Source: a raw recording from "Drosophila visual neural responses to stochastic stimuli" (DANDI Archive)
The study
The authors change ion channel expression in single cell types of the fly's motion-detection circuit, and ask how the timing of excitatory and inhibitory inputs affects the speed tuning of the direction-selective T4 (light edges) and T5 (dark edges) neurons. Mi1 is one of the excitatory inputs to T4.

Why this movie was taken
It is one of many recordings across manipulated and control flies. This living female overexpresses the potassium channel slowpoke in Mi1. Two-photon imaging (930 nm) of the optic lobe; T4 and T5 carry GCaMP6f, brighter when calcium rises. Left: fluorescence, fixed contrast. Right: dF/F against each pixel's 25th percentile in this clip, black -93.0% to white +530.7%. The session included random gratings, but stimulus content and times for this clip are not stored. 0 to 59.69 s, 195 frames, each averaging 4 raw frames (stated rate 13 Hz), from the first 780 of 12762; brief events are blurred. Smoothed by 1 px; scale not recorded; orientation may be rotated or mirrored. Stored frames appear motion-corrected; black margins and jumps can remain. Horizontal stripes or uniform flicker are probably stray stimulus light. The clip was not chosen for its content and may be uneventful.

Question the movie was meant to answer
How does T4 and T5 calcium activity behave over time during visual stimulation when Mi1 overexpresses slowpoke?

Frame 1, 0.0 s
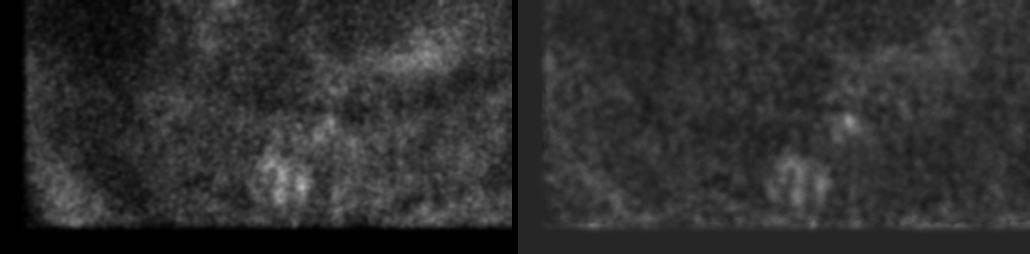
T4 and T5 are the fly's first direction-selective neurons. T4 dendrites in the medulla collect light-edge signals, T5 dendrites in the lobula collect dark-edge signals, and both send axons to the lobula plate, where each layer receives terminals tuned to one of four directions. T4 computes direction by combining excitation, partly from cholinergic Mi1, with inhibition from neighbouring points in space at different delays. Slowpoke is a calcium-activated potassium channel, so extra copies in Mi1 should change how quickly Mi1 repolarizes and therefore when its excitation reaches T4. T5 lies outside that direct pathway, but the shared GCaMP6f does not separate the two types here.

At the start most of the labelled neuropil is quiet: GCaMP6f is dim and grainy, and dF/F sits near baseline across most of the tissue. Two places stand out, a rounded, internally streaked cluster of processes and a small spot beside it, both raised in dF/F as well as fluorescence, so their calcium is probably above their own resting level rather than the indicator simply being denser there. The diffuse band farther off is bright but only weakly raised, which fits mainly resting, well-labelled neurites. One frame cannot exclude tissue shift, nor tell visual drive from spontaneous activity, and I cannot assign layers.

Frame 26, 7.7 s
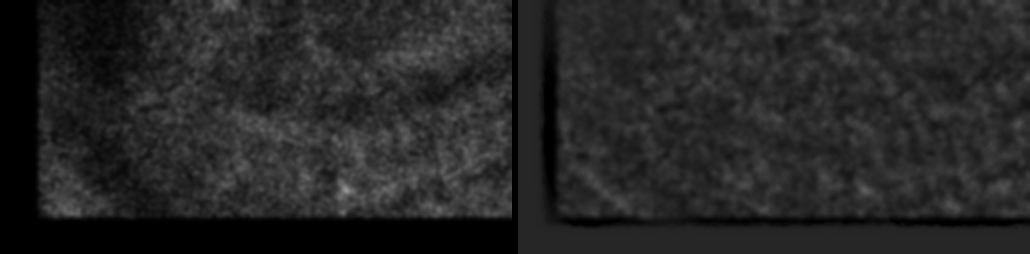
The active T4/T5 cluster falls silent almost at once: the streaked group of processes and its neighbouring spot are still weakly raised at 0.3 s, have lost most of their dF/F by 1.2 s and do not recover by 7.7 s. Loss of calcium drive followed by extrusion and buffering could explain this, since GCaMP6f itself releases calcium at roughly 1 to 5 per second at room temperature (PMC5138832). The whole neuropil dims as well, by about a fifth over the first 4 s, so much of the population was probably recovering from earlier excitation; bleaching could add to this. The layers keep their place relative to the field border, which argues against sideways movement of the brain, though a brief focus change at the start cannot be excluded.

Afterwards the population stays near baseline, with only faint, isolated spots that do not persist or spread; the dark edge at 7.7 s comes from frame displacement. Probably no effective stimulus is reaching these cells. Control flies are about as quiet at this point of their recordings, so slowpoke in Mi1 is not needed to explain the silence.

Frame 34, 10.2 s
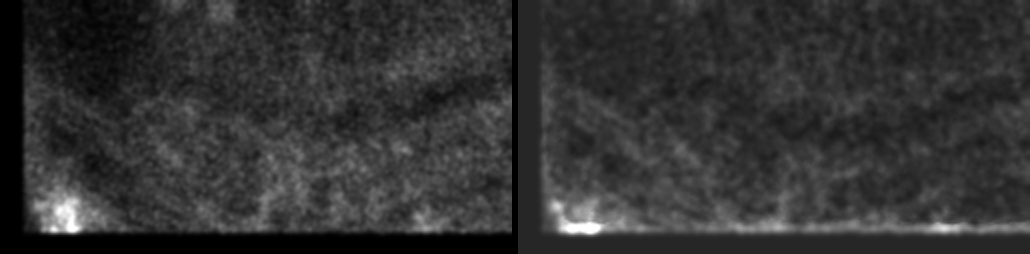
A small group of T4/T5 processes in the corner tissue, at the edge of the imaged field, begins to fill with calcium. Its GCaMP6f fluorescence edges up at 9.8 s and is nearly twice its resting level by 10.2 s, while the border and the layers hold still. Synaptic depolarization opening calcium channels could raise the indicator this quickly. A small focus change is not excluded, because thin processes elsewhere become clearer at the same moment, but it would have to act mainly on one corner.

The curved band through the neuropil that rises in dF/F between 8.9 and 9.5 s is not activity. The layers and the frame border shift together, so the tissue keeps its place within the scanned field: image alignment, not brain movement, has slid bright layers over their dimmer reference pixels. The band fades at 9.8 s as the frame shifts back. The bright line along the border is newly exposed tissue. Most of the population stays near baseline.

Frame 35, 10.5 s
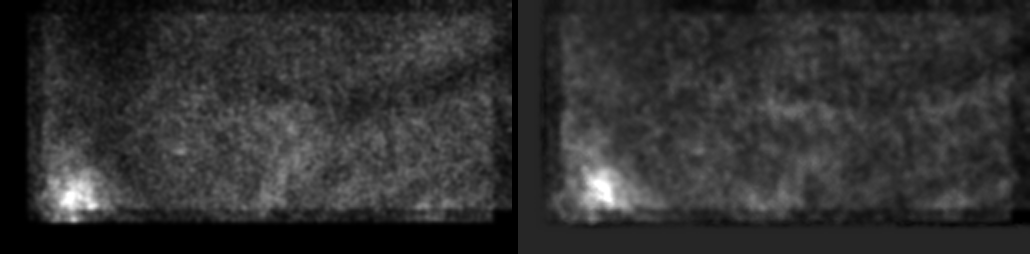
The corner group of T4/T5 processes is still gaining calcium, probably because its excitation continues. Measured against the field border, its GCaMP6f fluorescence climbs another fifth in 0.3 s, to more than twice rest. Its brightest core has a weaker halo of processes around it, as expected if several neighbouring neurites are recruited. The strip of high dF/F along the border has gone, as expected for briefly exposed tissue.

The group appears to move inward, but the border moves with it, so this is a shift of the image and not of the brain. The doubled frame edges show that image positions were mixed within this averaged frame, which blurs its fine structure and overstates the dF/F around it. The rise survives when this shift is undone, so sliding of bright tissue over dim reference pixels does not account for it. The rest of the population shows only faint, patchy rises near baseline, so T4/T5 activity is still confined to this one place.

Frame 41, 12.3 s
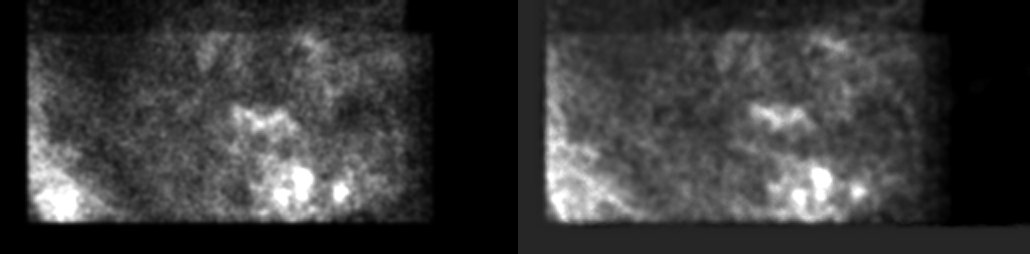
T4/T5 excitation now enters the main neuropil and starts to travel through it. The corner group loses calcium from 10.5 to 11.7 s, falling to about a third above rest. Meanwhile a small spot appears at 11.4 s across the dark unlabelled strip, at the near margin of the neuropil, and by 11.7 s a rounded, streaked cluster fills the tissue around it. The cluster looks like the group seen at the start but lies well away from it, so different neurites are active.

At 12.0 s much of the field is lost from view and the cluster has dimmed, with a small beaded group active farther along. By 12.3 s compact swellings there, the wavy process and the corner tissue are all bright, in fluorescence as well as dF/F, and about a third of the imaged area is raised. Retinotopic neighbours excited in turn by a moving edge would give the advance from spot to cluster to swellings, with the corner excited a second time. The image was shifted strongly at 12.0 and 12.3 s, which distorts sizes, but the layers keep their place within the scanned field, so displacement alone does not create the activity. Focus is least certain in these frames.

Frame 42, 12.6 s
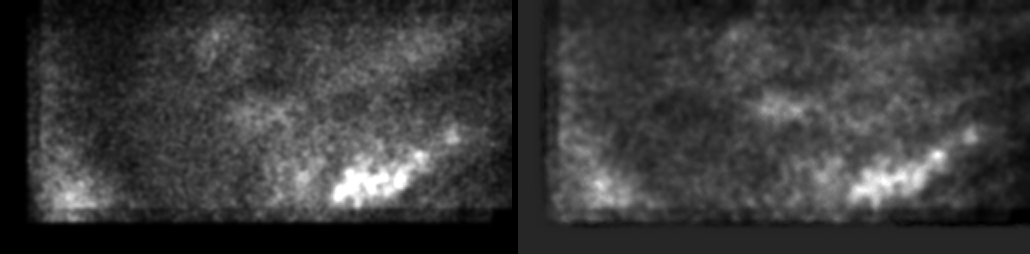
The T4/T5 excitation advances to a beaded row that now carries the strongest GCaMP6f signal, while the groups bright at 12.3 s lose calcium behind it. The row slants along the boundary between brighter and darker neuropil, and its beads could be synaptic swellings. In other recordings, motion in one direction activates T4/T5 terminals within a particular layer of the lobula plate (PMC5047565), but this row cannot be assigned to a layer.

The field extends farther than at 12.3 s, so the outermost bead is newly exposed. Most of the row, however, lies where tissue was already imaged and dim. The layers shift with the field border, so the brain is almost still under the scan and a sideways slide cannot produce the row. Calcium entry is the likelier cause, although image positions are mixed in this frame and a change of focus cannot be ruled out.

The wavy process and the corner tissue dim nearly in place, which fits calcium clearance. Most other neurites are only weakly raised.

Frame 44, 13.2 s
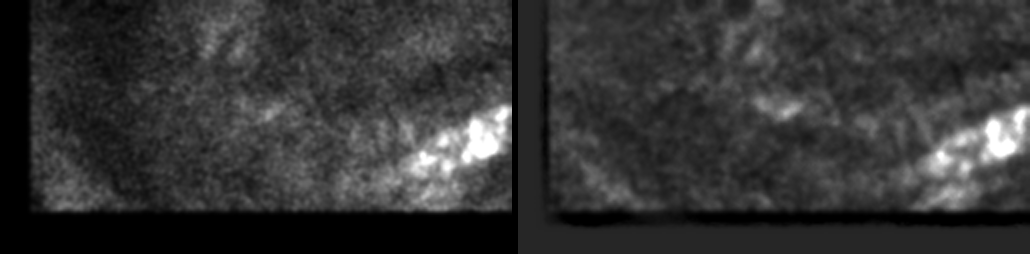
Calcium activity is probably travelling along a layer of T4/T5 processes, as successive neurites are excited and earlier ones recover. At 12.6 s the strongest GCaMP6f signal fills one stretch of the beaded row. By 12.9 s it has moved on to compact swellings farther along, and by 13.2 s it reaches the edge of the imaged field while the first stretch has dimmed strongly. The active centre covers nearly a quarter of the field width in 0.6 s. T4/T5 projections are retinotopic, so an edge or bar crossing neighbouring receptive fields would produce such a sweep, with calcium clearance and indicator decay leaving the trailing side dim.

The wavy process stays in place and the border shifts little between 12.9 and 13.2 s, so sideways displacement does not explain this. A changing focal plane cutting an oblique layer could mimic propagation, but the layering elsewhere stays recognisable. Visual drive is the best explanation, because control flies show sweeps in the same direction within about a second of this time in their own recordings. The same agreement means that nothing in the sweep's occurrence points to slowpoke. The corner tissue keeps dimming and most other neurites stay quiet.

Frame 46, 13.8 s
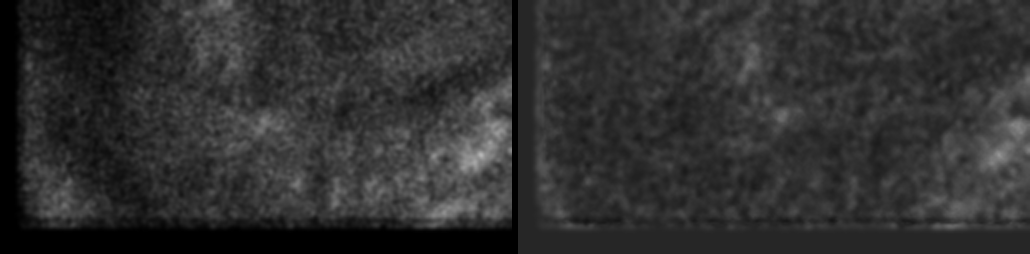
The active T4/T5 row is shutting down within about 0.6 s, probably as excitation moves out of view and calcium is pumped out and buffered. At 13.5 s the stretch farther from the field edge has dropped nearly to baseline, leaving one compact core within a haze of GCaMP6f signal near the edge. By 13.8 s the edge region is still some 45% above rest, but its core has lost its contrast. The order continues the earlier sweep: each part goes dim after the front has passed it. Any activity beyond the field is invisible.

Between 13.2 and 13.5 s the border jumps and the swellings blur together. That jump is a shift of the image, and the layers move with it. Measured against the border, the edge signal still falls by a fifth in that step and by another fifth in the next. The loss is therefore real calcium clearance, departure of the front, or both, and not tissue sliding away, though slight defocus may add to the blurring. The wavy process also fades to a faint spot, and the wider population stays near baseline.

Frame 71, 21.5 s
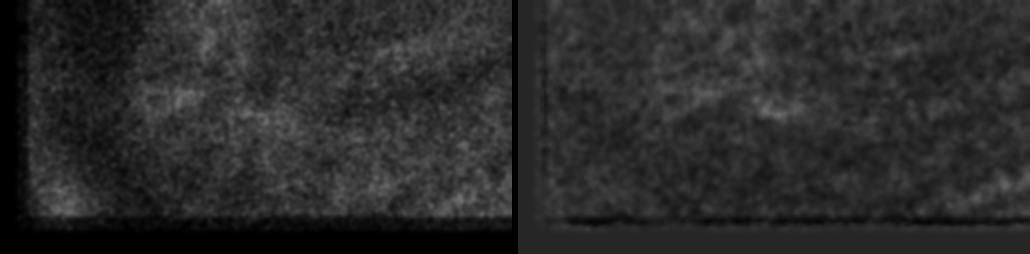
A compact group of T4/T5 neurites, the wavy process seen at 12.3 s, probably undergoes a brief, local burst of calcium entry. It stays weakly raised from 15.1 to 18.5 s, is intensely bright in both fluorescence and dF/F at 19.1 s, where it has nearly doubled, and is back to a weak signal by 20.3 s, fading slightly more by 21.5 s. Synaptic depolarization opening calcium channels, followed by extrusion and indicator decay, fits this time course.

Neighbouring processes on one side of it brighten about 0.3 s later and stay raised until about 20.0 s, so activity may spread locally from the wavy group. The layers keep their place relative to the field border and their pattern remains recognisable throughout, so the burst is a good candidate for real activity; a brief focus change is not fully excluded.

The row at the field edge has mostly faded by 15.1 s, and most other processes stay near baseline. The same site brightening twice suggests repeated excitation. This flare is not clearly present in every control fly at this time, so its trigger is less certain than that of the earlier sweep.

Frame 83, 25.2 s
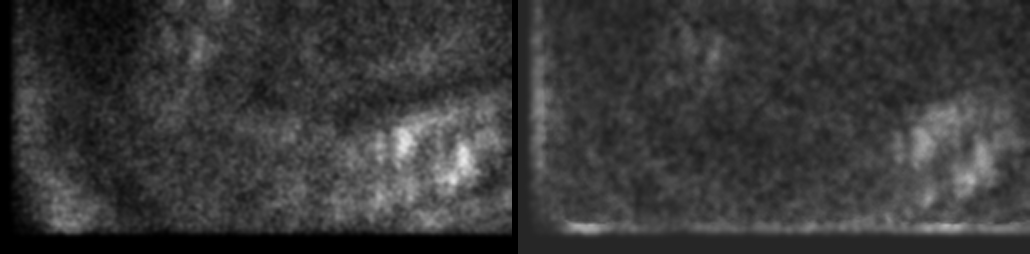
T4/T5 calcium activity sweeps across neighbouring neurites along much the same path as at 11.7 to 13.2 s. The wavy process brightens again from 22.5 to 23.4 s. The sweep, however, starts beyond it: at 23.7 s a spot appears at the neuropil margin beside the dark strip, and by 24.0 s a cluster is active there. By 24.6 s a compact ring-like group with a hazy band is active farther along, and by 25.2 s these are dim while a broader streaked group nearer the field's far side is bright. The active centre crosses about 60% of the field in 1.2 s. A moving edge exciting retinotopic neighbours in turn, with calcium clearance behind it, would produce this order.

The border jumps at several steps, but these are image shifts that the layers share, and the active site travels many times farther. Part of the narrow dF/F band is displaced layers, and the bright margins at 25.2 s are newly exposed tissue; the diagonal streak at 24.0 s is a real, brief rise in a thin layer along the dark strip. Refocusing is a weaker alternative, since the layering stays recognisable. Control flies again sweep in the same direction at about this time, so a shared visual stimulus is the likeliest cause.

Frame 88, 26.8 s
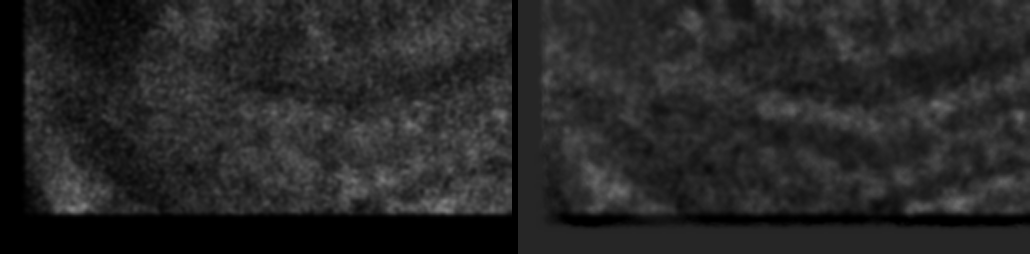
The T4/T5 activity sweep runs on to the far edge of the imaged field and then ends, probably because the excitation has passed on and calcium is being cleared behind it. At 25.2 s the active group has two bright parts. By 25.5 s the trailing one has dropped to a faint spot while GCaMP6f signal fills a slanted stretch of neurites reaching the field edge. The borders barely move between these frames, so this step favours real propagation along neighbouring, retinotopically arranged processes.

The edge signal then decays in place: it is about half lost by 25.8 s and almost at rest by 26.2 s, when the borders are nearly back at their 25.5 s position. Sideways displacement therefore cannot explain the loss, and a fall over about 0.6 s fits GCaMP6f decay. The wavy process is already back at rest by 25.5 s, leaving the population near baseline at 26.5 s.

The curved dF/F bands at 26.8 s are displaced layers: the layers and the frame border shift together, and raw fluorescence hardly rises. They report an image shift over dimmer reference pixels, not calcium.

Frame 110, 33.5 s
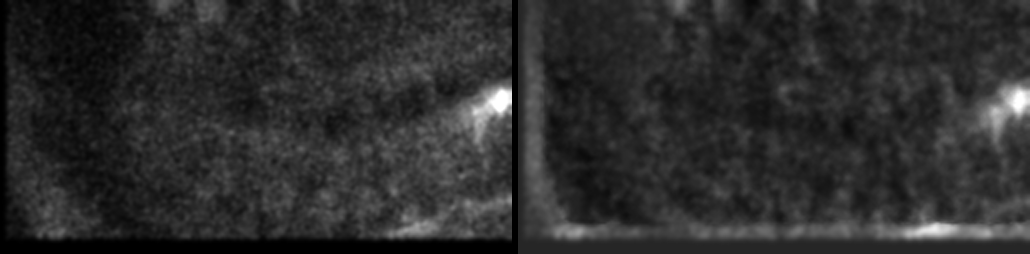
T4/T5 processes stay near resting calcium for several seconds, then one compact group at the edge of the imaged field, probably excited synaptically, rises sharply in GCaMP6f signal. From 28.0 to 32.9 s no group stands out. The curved bands of 26.8 s are gone by 28.0 s, when the border moves, and only faintly return at 28.9 s when it moves back, as expected of displaced layers.

The group is already raised at 33.2 s. By 33.5 s it has more than doubled and shows a saturated core and a tapering branch reaching into the neuropil, bright in fluorescence as well as dF/F. The tissue keeps its place relative to the border and the layering elsewhere is as distinct as before, so neither sliding nor a large refocus explains the rise. A slanted streak near another border also brightens, beyond the newly exposed strip there. Cells outside the field may already have been active. The quiet pause shows that activity is intermittent. Control flies pause and resume at nearly the same times, so the pause more probably reflects the stimulus than slowpoke.

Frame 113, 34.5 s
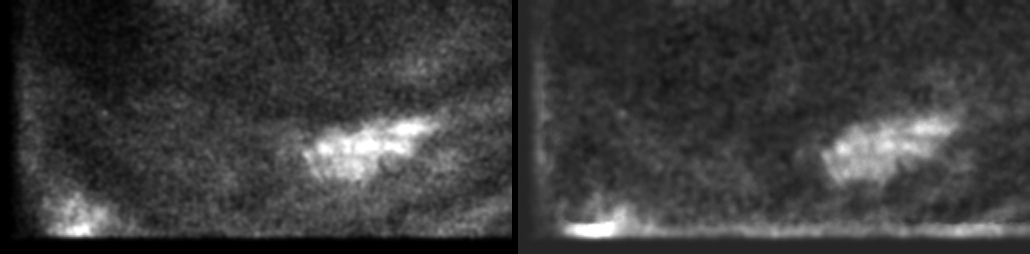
The T4/T5 calcium burst spreads inward from the field edge, probably because excitation passes through retinotopically neighbouring neurites. By 33.8 s, GCaMP6f signal fills a beaded row along the dark-bright neuropil boundary. At 34.2 s its brightest core is farther inward, beside thin crossing processes that could be columnar neurites. By 34.5 s a broad, streaked group is active still farther in, while the row behind it has faded, consistent with calcium clearance. The active centre crosses about a third of the field in 1 s.

The activity advances much farther than the field's side border shifts, and in the opposite direction, so sliding cannot explain it. The last step is weaker evidence in detail: the fine processes vanish and the group widens and blurs, as mixed image positions or some refocusing would cause.

Corner tissue also brightens abruptly at 34.5 s. Newly exposed tissue contributes along the border, but the rise of about half remains when positions are matched, so calcium entry there is probable. A moving edge is the likely driver: control flies show inward sweeps at nearly this moment, along the equivalent boundary in one of them. A slowpoke effect cannot be read from the sweep itself.

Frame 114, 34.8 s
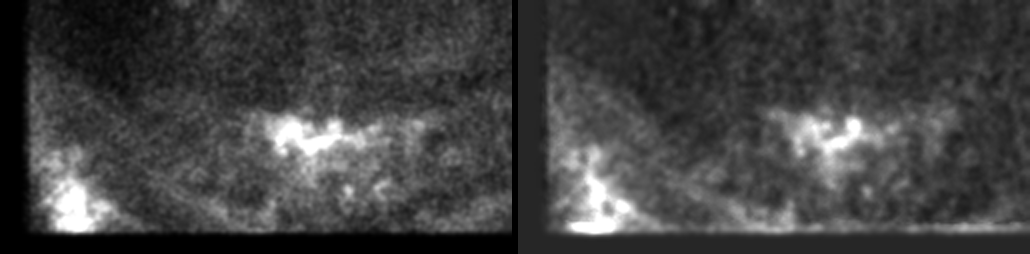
Excitation in the T4/T5 group probably keeps moving inward along neighbouring processes while the part behind it recovers. GCaMP6f signal now concentrates in compact, partly fused swellings toward the group's inner end, while the outer streaks and the broad haze beside them have dimmed, as expected if calcium is cleared there. The active core moves opposite to the side border and several times farther, so sliding fails. The group changes from broad to wavy, and isolated spots and a thin diagonal layer emerge nearby, so a slightly different section may add to the redistribution.

The corner tissue more than doubles in 0.3 s, to over three times its level before the burst, and brightens over a larger area in fluorescence and dF/F. Both borders moved inward, so newly exposed tissue cannot explain this, and the layering elsewhere remains recognisable, so calcium entry is the likeliest cause. The dark strip separates this tissue from the sweeping group. Simultaneous activity on both sides would arise if one stimulus edge drove two separate retinotopic maps, for example T4/T5 dendrites in one neuropil and their terminals in another; the anatomy here is too uncertain to decide.

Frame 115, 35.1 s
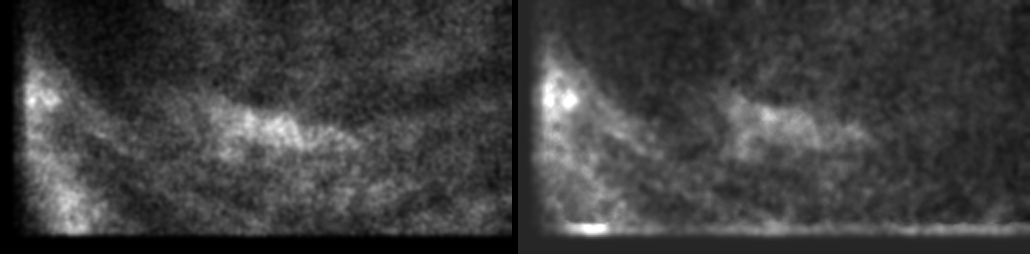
The T4/T5 sweep moves on inward while its earlier part loses calcium. The saturated swellings give way within 0.3 s to a broad, streaked patch of more moderate GCaMP6f signal, whose inner side extends farther in the direction of the sweep and now covers the wavy process. The side border moves the same way but less far, and the advance remains when that shift is removed, so the front has really progressed. Loss of the compact swellings fits calcium clearance, perhaps with slight defocus.

Across the dark strip, activity also travels. The corner tissue dims to a diffuse haze while two compact swellings farther along the side edge brighten, in fluorescence and dF/F, to about twice their level 0.3 s before. The inner one lies in tissue imaged at 34.8 s, so border exposure cannot create it. Curved layers become clearer around it, but the layering in the rest of the neuropil is unchanged, so new calcium entry is likelier than a different optical section. The corner and then the side edge would be excited in this order if a moving edge crossed a second retinotopic array.

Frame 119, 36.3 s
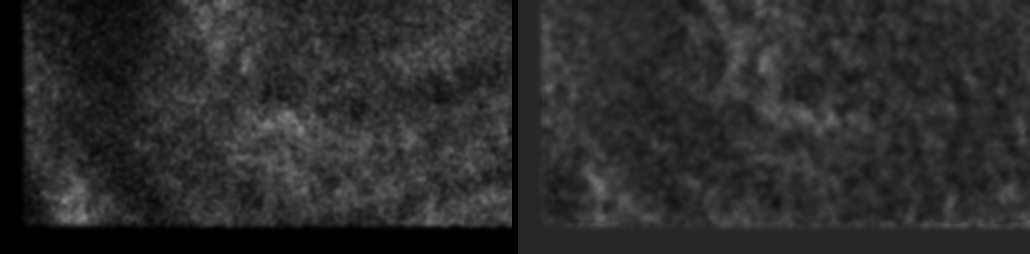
T4/T5 calcium falls back toward rest at both active sites, probably because excitation has ended and calcium is being extruded and buffered. The side-edge tissue loses about a third to a half of its GCaMP6f signal with each 0.3 s step and is close to rest by 36.0 s, while the neuropil group weakens to a faint patch by 35.7 s. The curved layer beside the swellings stays recognisable at 35.4 s and fades only afterwards, so a focus change that removes everything together fits poorly.

The sweep has a tail. As the neuropil group fades, a branch beyond it, previously quiet, brightens at 35.4 s and peaks at 35.7 s as a compact streaked group about 60% above its earlier level, then declines. These may be the last neurites the excitation reaches. The image shift at 36.3 s carries the layers with it, so part of the wavy trace there is displaced tissue, but the wavy process itself keeps a small excess of calcium.

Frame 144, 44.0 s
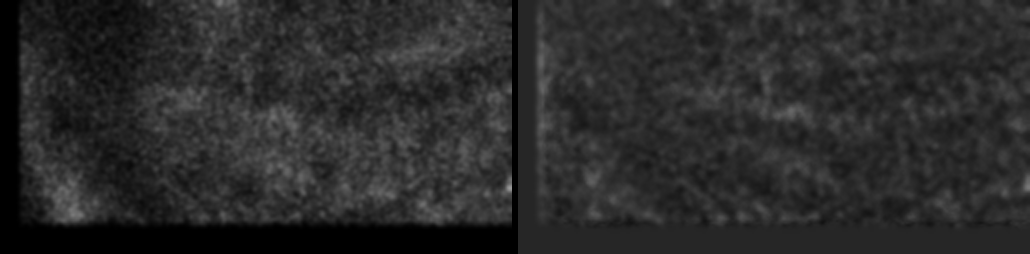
T4/T5 neurites stay near resting calcium for most of this interval, probably because little effective excitation reaches them. No group repeats the strong bursts or sweeps seen from 33.5 to 35.1 s.

The wavy process keeps a weak, fluctuating GCaMP6f signal. Its middle stretch remains raised at 37.5 s after the border moves back, while the branch leading to it disappears, so low residual calcium there is likely.

The corner tissue rises slowly from about 39.7 s, peaks about 30% above its earlier level at 41.8 s, and is back by 43.7 s. The slow rise remains when positions are matched to the border, so it is probably slight calcium entry and not displaced tissue; the wavy process flickers up with it at 41.8 s, which hints at a weak shared drive. The fainter diagonal streak there at 42.8 s coincides with an image shift and is probably displaced tissue. A small spot at the opposite edge at 44.0 s could be the start of new activity, but one frame cannot show this. A pause of this kind also occurs in control flies at this point, so it is no sign of slowpoke.

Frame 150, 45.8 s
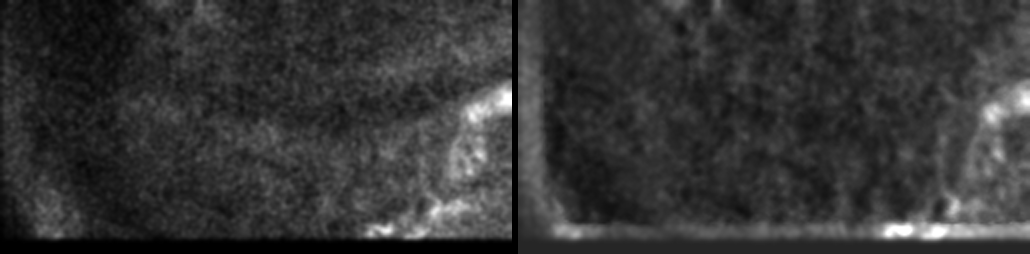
T4/T5 neurites rest until about 45.2 s; then a large group at the far edge of the field brightens, most probably from calcium entry. The small spot at 44.0 s fades by 44.3 s, so it was not the start of sustained activity. At 45.5 s GCaMP6f signal appears at two places along that edge, and by 45.8 s both are intense in fluorescence and dF/F, joined by thin processes and beads. The edge region nearly doubles in 0.6 s. Two sites lighting up along one edge could be a group recruited together, or the front of a sweep entering the field from outside.

The image shifts towards the opposite side from 44.9 to 45.5 s, but the layers shift with the border, so the brain is still under the scan, and the borders barely move during the steepest rise. Sliding therefore fails. The layering elsewhere stays as recognisable as in the quiet period, so a large refocus is unlikely, though a small one cannot be excluded. The bright margins are partly newly exposed tissue. Most other processes stay near baseline. Control flies become active at the same time, which points to a shared visual stimulus.

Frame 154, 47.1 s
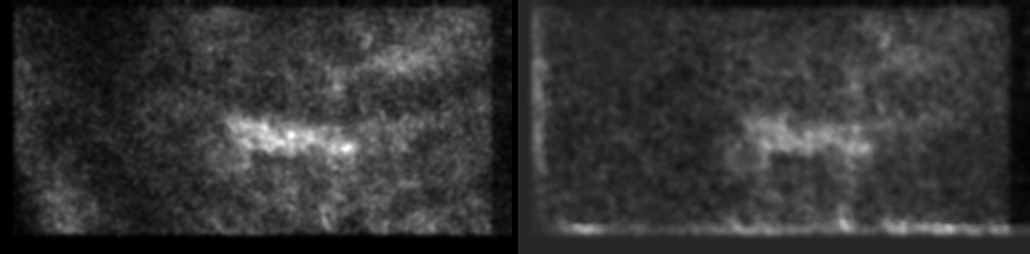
The T4/T5 burst becomes another sweep, with excitation passing inward from the field edge along one thin layer while calcium is cleared behind it. At 46.2 s the two edge sites blur into a streaked group bounded by a slanted row. By 46.5 s GCaMP6f signal fills beads farther along that row, by 46.8 s it peaks in one compact swelling, and by 47.1 s a more inward stretch is brightest while the starting region is near baseline. The active centre crosses about a third of the field in 0.9 s, in the same direction as at 33.5 to 34.8 s.

From 45.8 to 46.8 s the borders move far less than the active front, so sliding cannot explain the advance; slight refocusing remains possible. In the last step the frame jumps and the outermost tissue is lost from view, but the advance remains when positions are matched to the border.

A second, parallel band across the dark gap also brightens from 46.2 to 46.8 s, then dims. Two layers could share one moving stimulus. Control flies also sweep inward at this time, so visual drive is likely; neither layer identity nor a slowpoke effect can be read here.

